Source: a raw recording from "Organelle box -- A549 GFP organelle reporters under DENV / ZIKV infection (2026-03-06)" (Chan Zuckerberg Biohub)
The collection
Live A549 human lung adenocarcinoma cells, each well carrying one GFP-tagged organelle marker, were imaged in 3D every 6 h on a spinning-disk confocal in two uninfected wells, a Dengue-virus well and a Zika-virus well, so that organelles and cell shape can be compared across conditions. With this marker there are 18 uninfected fields (wells A5, B5), 9 Dengue (C5) and 9 Zika (D5).

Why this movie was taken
It is one uninfected control field, from well B5; no virus was added. Left panel: GFP-tagged ATP1B3, a plasma membrane marker, as a maximum projection that may not span the whole cell depth, shown with gamma 0.7 and fixed contrast; the brightest parts can saturate. Right panel: label-free phase of the same field, one plane, reconstructed from brightfield. Scale 0.353 µm per pixel. Only 4 frames, at 0, 6, 12 and 18 h after the first frame; cells can move, divide or detach unseen between them. There is no correction for bleaching, drift or focus. Fields of one well may overlap and are not independent replicates. The field was not chosen for what it shows and may be uneventful.

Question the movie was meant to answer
Without virus, do the ATP1B3 signal, cell shape and area covered by cells change over 18 h, and if so how?

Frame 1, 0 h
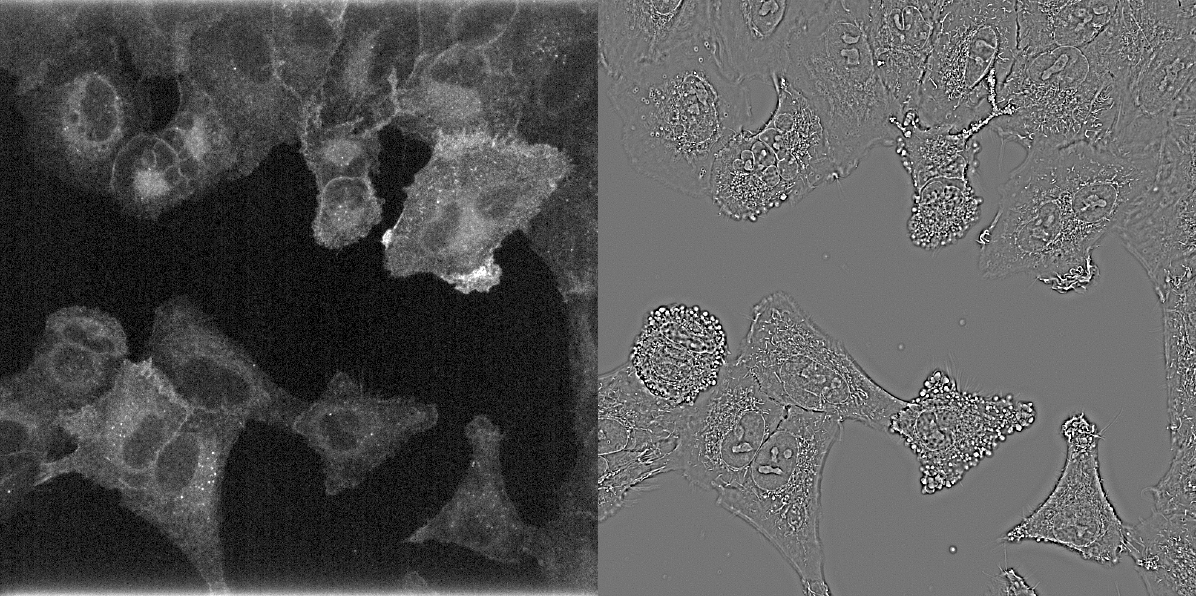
These A549 cells, a human lung epithelial tumour line, carry GFP on ATP1B3, the β3 subunit of the Na⁺/K⁺-ATPase. In cells generally, the β subunit helps the catalytic α subunit fold, leave the ER and reach the plasma membrane, where the pump exports three Na⁺ and imports two K⁺ per ATP, sustaining ion gradients and cell volume. The tag reports where the protein sits, not pump activity. With no virus added, this field tests how much membrane signal, shape and coverage drift on their own over 18 h.

At the start the culture is subconfluent: islands of spread cells and a few nearly isolated ones border a large open gap. ATP1B3 outlines cell margins and some cell–cell contacts, spares the nuclei, and also appears in puncta and perinuclear pools, probably endocytic and secretory compartments. Levels differ between cells. The large, bright cell or pair with two nuclei is strongest in patches at its gap-facing edge, probably ruffles, where folded membrane stacks more signal into the projection.

Not every cell is flat: in phase, one at the lower island is rounded with a beaded rim, and several others have knobbly margins, suggesting blebbing. Division, weak adhesion or stress could each explain this, so uninfected cells already vary considerably.

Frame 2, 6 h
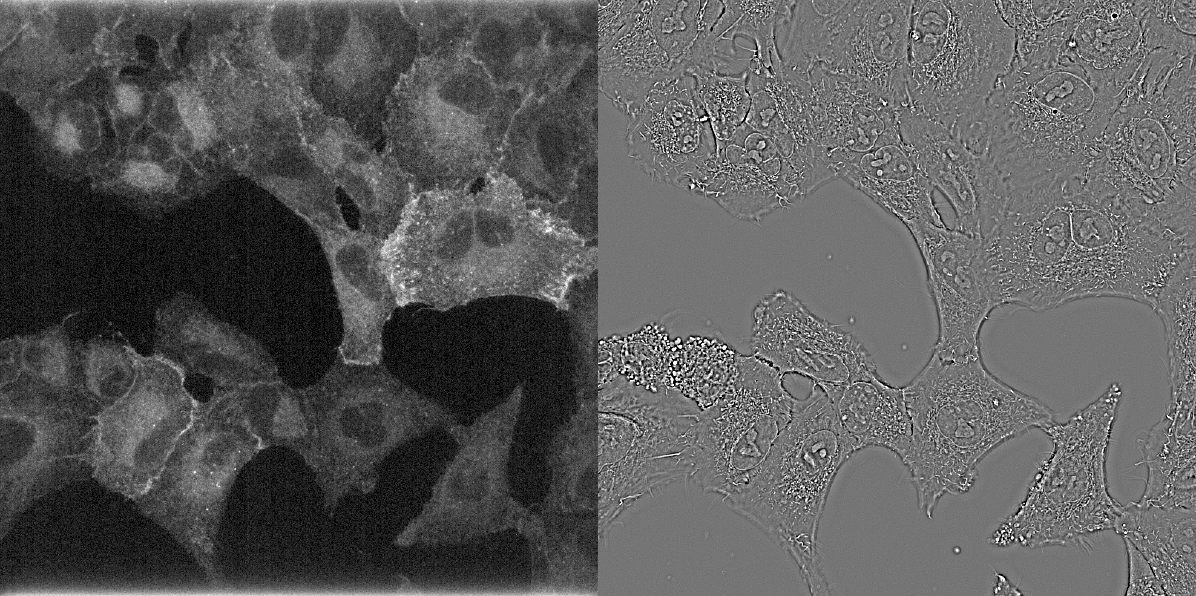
The two islands have now joined: the cells flatten, spread into the open area and probably crawl toward one another, raising coverage from about 63% to 71% of the field and splitting the gap into smaller bays. A cell from the upper island, probably part of the knobbly stalk that hung into the gap at 0 h, has stretched into a column that meets the lower island, with ATP1B3 bright along its blunt tip, where ruffled or overlapping membranes could add signal. The bays have smooth, inward-curved edges, as expected when cortical actomyosin pulls between adhesion sites, though actin is not labelled here.

The bright cell or pair has lost its gap-facing ruffles and is now strongest along its sides, mostly against neighbours, so those patches were temporary. Its two nuclei, apart at 0 h with no border visible between them, now abut. The thin line between them could be their closely apposed envelopes, a membrane fold or a cell border.

The knobbly cell beside the lower island, if correctly matched, is now flat and mostly smooth-edged, which argues against its having been dying. Where one round, beaded mass stood at 0 h, two blebbing bodies lie side by side, each with a nucleus. The mass already showed two nuclear profiles, so it may have been overlapping cells that separated or a dividing cell whose daughters parted; neither was seen happening.

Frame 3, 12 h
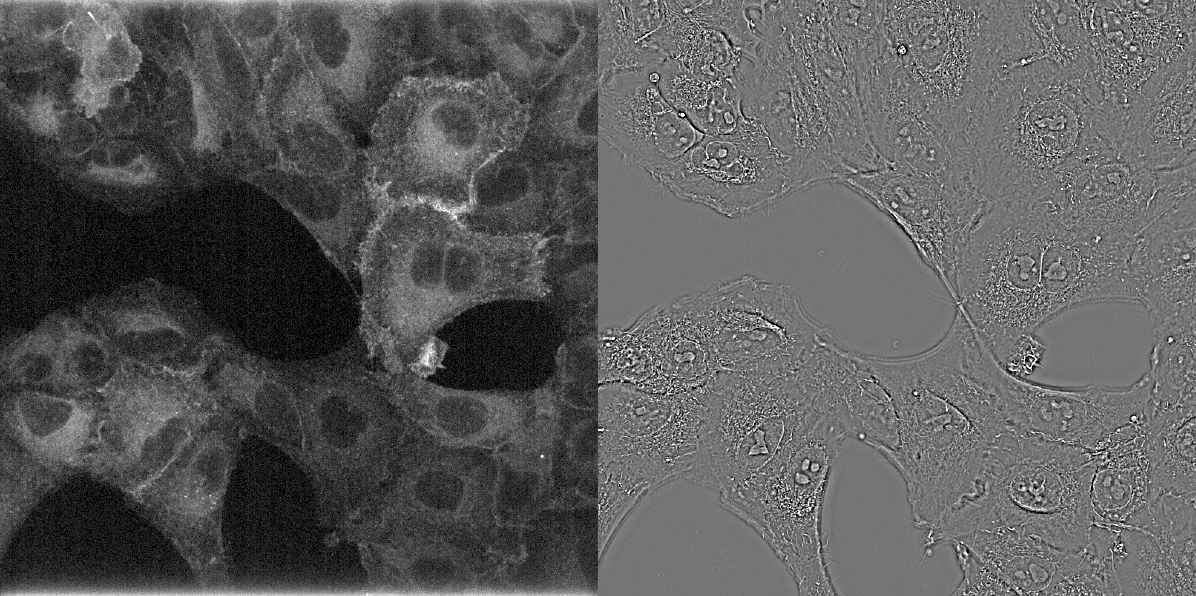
The cells keep closing the gaps without virus, and coverage reaches about 80%. The largest change is at the lower right, where one triangular cell stood largely in open space at 6 h: at least four nuclei now lie in a continuous sheet. Spreading alone cannot add nuclei, so cells probably crawled in from beyond the field or divided unseen. The bay beneath the bright cell has shrunk from about 2,200 to 900 µm².

The bridge between islands has been remodelled. The column cell has probably pulled back, leaving the thin strand along the gap edge, while the bright cell has extended down to the lower island. The knobbly, intensely ATP1B3-rich body at its gap-facing corner is probably a ruffling or blebbing protrusion, though a small rounded cell or fragment is possible. ATP1B3 is now strongest where this cell meets its bright upper neighbour, where two labelled membranes may overlap.

The line between its nuclei spans only where they touch, with shared cytoplasm around them, favouring one binucleate cell with closely apposed nuclear envelopes.

The blebbing margin of the lower island has become a broad, flat edge. Two nuclei lie about where the two blebbing bodies were, so those cells probably respread. At the upper left, an irregular ATP1B3-rich cell now overlies its neighbours; it was not there at 6 h and probably moved in.

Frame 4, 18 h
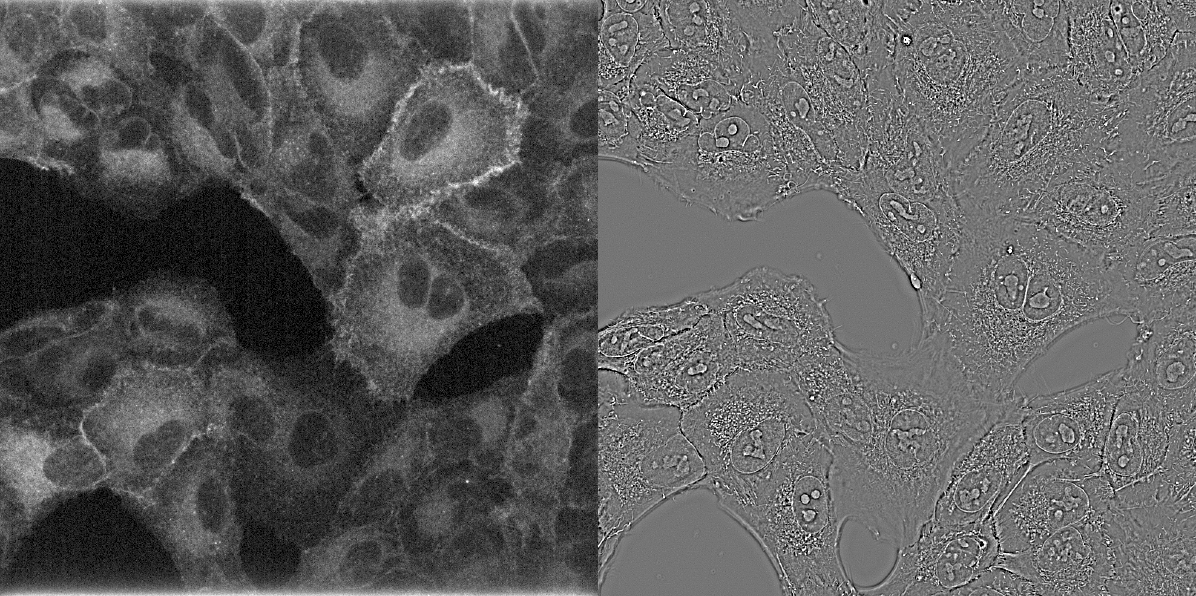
The cells still spread into open space without virus, taking coverage to about 87%, but gap closure is uneven. A weakly labelled cell of the lower island, probably the one that was angular and knobbly at 0 h, has pushed a broad, thin lamella into the middle lower bay, leaving a small rounded hole, about a fifth of the former bay. The bay beneath the binucleate cell has lost over two-fifths of its area, while the large gap and the lower-left bay have each lost about a fifth.

The binucleate cell has widened its foot between the islands. The thin strand beside it is gone, probably retracted, since the former column cell now ends in a compact phase-bright bead. The knobbly, ATP1B3-rich body has vanished, which fits a resorbed protrusion, though detachment is possible. The two nuclei have shifted but stay pressed together in shared cytoplasm with no border across it, supporting one binucleate cell.

ATP1B3 now outlines most of the upper bright cell, whose contact with the binucleate cell has shortened as a neighbour wedges between them. The bright upper-left cell of 12 h is no longer where it lay; it has moved, spread or detached.

Over 18 h, then, coverage rises and blebbed margins become scarce here. Mean ATP1B3 signal over cell-covered area stays within a few percent of its average while the protein redistributes, so an infection effect must be judged against this variation.

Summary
These uninfected A549 cells close open space while redistributing a membrane protein along their margins. ATP1B3 is the β subunit that, in cells generally, helps the Na⁺/K⁺-ATPase reach the plasma membrane; here it marks margins, contacts and internal pools, not pump activity.

At 0 h the islands were separated by a large gap, and several cells had blebbed or knobbly margins. By 6 h a stretched cell bridged the islands and the bright binucleate cell had lost its gap-facing ruffles. By 12 h the binucleate cell had taken over the bridge, and ATP1B3 was strong at its contact with the upper bright cell. At least four nuclei then occupied the lower right, where one triangular cell had stood, so migration or unseen division added to spreading. By 18 h a weakly labelled cell's thin lamella had filled most of the middle lower bay, and ATP1B3 outlined most of the upper bright cell. The smooth, inward-curved gap edges suggest actomyosin tension, which was not imaged.

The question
Largely answered for this field. Coverage rises without virus, from about 63% to 71, 80 and 87%; the last gain is slightly smaller, but less open space remained. It also rose in three other uninfected fields, from 72–76% to 86–93%. Shape changes too, from several rounded or knobbly cells at 0 h to mostly flat ones at 18 h. Mean ATP1B3 signal over cell-covered area shows no trend: it varies by about 5% around its average, with no sign of overall loss. Single cells do change: in the binucleate cell, outlined by hand, mean signal falls by about a third as its area grows by about a quarter, so thinning and lost ruffles probably contribute. A cell at the left edge of the lower island shows the reverse, with brighter perinuclear signal by 12 and 18 h, if correctly matched. Total protein remains unresolved, because thickness and overlap affect projections and bleaching is uncorrected. Four time points cannot resolve the events between them.

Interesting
First, blebbed margins are widespread at 0 h but scarce by 18 h, and two blebbing bodies at 6 h are probably the flat cells there at 12 h. In freshly plated human stem cells, blebbing usually subsides within about an hour and cells then spread (PMC6414319), so plating alone probably does not explain blebbing this late. Other uninfected fields still contain knobbly or rounded cells at 12 or 18 h, so this decline may be local. Handling, weak adhesion or unseen division are possible causes. Frequent imaging with actin and death markers would test them.

Second, some upper-left cells hold compact ATP1B3 pools beside their nuclei in every frame, coinciding with granular cytoplasm in phase, and some nuclei have labelled rims. Golgi or endosomal storage could explain the compact pools. Rims fit ER, where β subunits lacking an α partner are retained (PMC8192048). The pools are clear, their identity uncertain. Organelle co-labels, glycosylation assays and α1 co-expression would help.

Third, one cell probably remains binucleate for 18 h yet spreads and helps bridge the islands. Its nuclei were apart at 0 h and abutted from 6 h onward, and no border crosses the cytoplasm. Failed cytokinesis or fusion before filming could produce it; I am fairly confident of shared cytoplasm, not of origin. Three-dimensional membrane and nuclear imaging would confirm binucleation; frequent lineage imaging and mixing differently coloured cells would distinguish the origins.

